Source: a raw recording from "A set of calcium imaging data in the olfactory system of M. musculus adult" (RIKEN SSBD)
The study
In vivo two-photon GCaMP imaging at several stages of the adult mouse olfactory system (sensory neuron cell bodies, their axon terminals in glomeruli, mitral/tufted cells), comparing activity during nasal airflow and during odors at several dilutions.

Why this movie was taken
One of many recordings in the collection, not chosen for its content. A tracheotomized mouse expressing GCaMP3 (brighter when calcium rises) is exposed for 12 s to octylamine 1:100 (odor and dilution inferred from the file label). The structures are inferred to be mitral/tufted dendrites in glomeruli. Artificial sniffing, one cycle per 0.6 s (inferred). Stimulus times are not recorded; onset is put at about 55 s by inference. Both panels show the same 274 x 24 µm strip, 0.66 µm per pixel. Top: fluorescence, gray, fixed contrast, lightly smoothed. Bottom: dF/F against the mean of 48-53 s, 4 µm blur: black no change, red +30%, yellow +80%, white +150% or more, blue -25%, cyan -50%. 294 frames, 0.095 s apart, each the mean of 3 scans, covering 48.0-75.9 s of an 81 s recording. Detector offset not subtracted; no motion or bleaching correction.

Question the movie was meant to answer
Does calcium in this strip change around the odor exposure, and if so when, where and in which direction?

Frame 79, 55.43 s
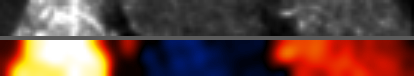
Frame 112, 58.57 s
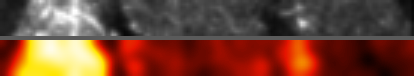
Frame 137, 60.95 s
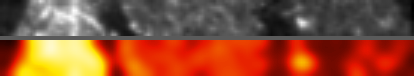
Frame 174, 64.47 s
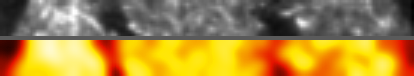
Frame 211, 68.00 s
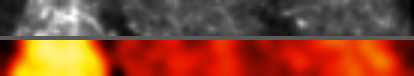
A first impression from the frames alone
The right glomerulus fires twice, with opposite spatial patterns: the first burst is strongest and longest beside the gap, while the second starts and later peaks in the far part. Seen: at 55.90 s the gap-side neuropil is strongest. At 56.76-57.52 s the far side has faded to a weak rise while the gap side stays high. From about 60.7 to 62.3 s the rise returns first at a few small foci in the far part and then fills in, and after 68 s the far part is strongest (71.90-75.04 s). The notes treat silence and re-excitation as glomerulus-wide. Known: tufts of one glomerulus share receptor input, and mitral and tufted cells can differ in latency and in inhibition. Inference: two groups of dendrites, such as early tufted and late mitral cells or differently inhibited sister cells, may carry the two bursts. The stretch could also contain two adjoining glomeruli.

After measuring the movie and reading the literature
Two sides of one glomerulus follow different clocks
In all four recordings of one field in one mouse, two sides of what looks like a single smell-processing unit start together when an odor arrives, but one side leads and lingers in the first burst while the other recovers sooner and ends up stronger after the odor.

What could not be tested comes first. There is no depth stack, cell identity, second odor or measured input, so 'one glomerulus' and every mechanism below are inference. The counts are four recordings of one field in one animal.

The right-hand stretch starts 0.31-0.37 s after the left glomerulus, falls nearly silent, climbs again during the odor, dips near 67-68 s and fires strongly after the inferred odor end. In 4 of 4 recordings the gap side is about 1.5 times the far side in the burst and about 3 times in the decay, while after odor it is only 0.73-0.85 of the far side. Far neuropil also reaches 30% of its re-rise before gap neuropil in 4 of 4. Pixel maps of these indices correlate at 0.84-0.97 between recordings.

Several measurements go against the reader's version. A bright gap-side body reaches 30% of its own re-rise first in 4 of 4, though by a fixed size it is first in only 3 of 4. The gap-side excess during the silence disappears in 3 of 4 after subtracting the dark strip, so it may be glare. At +6 to 7 s one recording shows no reversal, and late-odor ratios are close to 1. Burst and post maps still correlate at 0.71, and one time course explains 92-95% of variance. 'Shifted weights' is fairer than 'opposite patterns'.

Processing: the movie averages three scans per frame, smooths lightly and fixes contrast. That could blur onset differences below 0.1 s, and the unsubtracted detector offset affects the size of dF/F. It could not reverse amplitude order in the same pixels, and the order survives in raw dF with the strip subtracted. A single plane could hide a second glomerulus.

I infer one glomerulus with common input and output elements that adapt or are inhibited differently (0.58). Two touching glomeruli remain a serious rival (0.28): resting fluorescence dips slightly near column 108, close to the step in decay. Against it, both sides start within 0.03 s and share the whole sequence. Early tufted versus late mitral cells is untested.

The nearest paper I opened, PMC6597857, shows sister tufted cells of one glomerulus with different timing; PMC5890244 shows diverse M72 sister cells. What is left as new is one repeatable case in which the stronger side of the neuropil changes between the onset burst and the after-odor firing. The source paper could not be read.

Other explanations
Two abutting glomeruli (0.28). For: decay index steps from about 0.5-0.6 to 0.3 near columns 102-108, beside the shallow dip in resting fluorescence. Against: near-equal onset and shared sequence of burst, silence, re-rise and after-odor firing. Not excluded without depth.

Mixed receptor input to one glomerulus (0.07). For: about 5% of glomeruli in mice with intact OMP (PMC6265328). Against: common onset.

Glare or out-of-focus light (0.05 as sole cause). It can explain the gap-side trough excess in 3 of 4. It cannot explain burst, decay or post-odor order, which survive subtraction in 4 of 4.

Focus or motion (0.02). Against: small in-plane shift; left-glomerulus structure correlates at 0.87-0.91 between burst and post, 0.99-1.00 between burst and decay. The lower post value leaves a small axial change possible.

Indicator saturation. May lengthen gap-side decay; cannot reverse the amplitude order in the same pixels. Rejected as sole cause.

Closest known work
Nearest: PMC6597857 (passages opened): two-photon, artificial inhalation; sister superficial tufted cells of one glomerulus differ in onset, time to peak and duration. Same: diversity within a glomerulus. Left as new: a repeatable change of the stronger side within the neuropil between onset burst and after-odor firing, in one case.

PMC5890244 (passages opened): M72 sister mitral/tufted cells respond diversely, but stereotypically to the strongest ligand; spikes, awake, no spatial map.

PMC8059884 (passages opened): adapting, facilitating or biphasic glutamate input to tufts per glomerulus; no within-glomerulus reversal in the passages read.

PMC6265328 (passages opened): input microdomains in single glomeruli, defined by odor tuning.

PMC6397951 (passages opened): juxtaglomerular cells of one glomerulus share onset latency, as the two sides nearly do here.

PMC3610170 (passages opened): time courses treated per glomerulus.

PMC8270923 (not opened): different presynaptic patterns within Xenopus glomeruli.

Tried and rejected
NMF with 1-4 parts on held-out recordings: the second part adds only 2-3 points of variance, so the effect is secondary. Sniff phase: no clear two-group split; differences up to about 0.4 rad. Drift, repeated frames and saturation do not explain it. Dark-strip subtraction removed the trough difference in 3 of 4. Middle-glomerulus halves are a poor control: ratios 0.99-1.19 in later windows, 0.26-1.05 in the burst where signal is near zero.

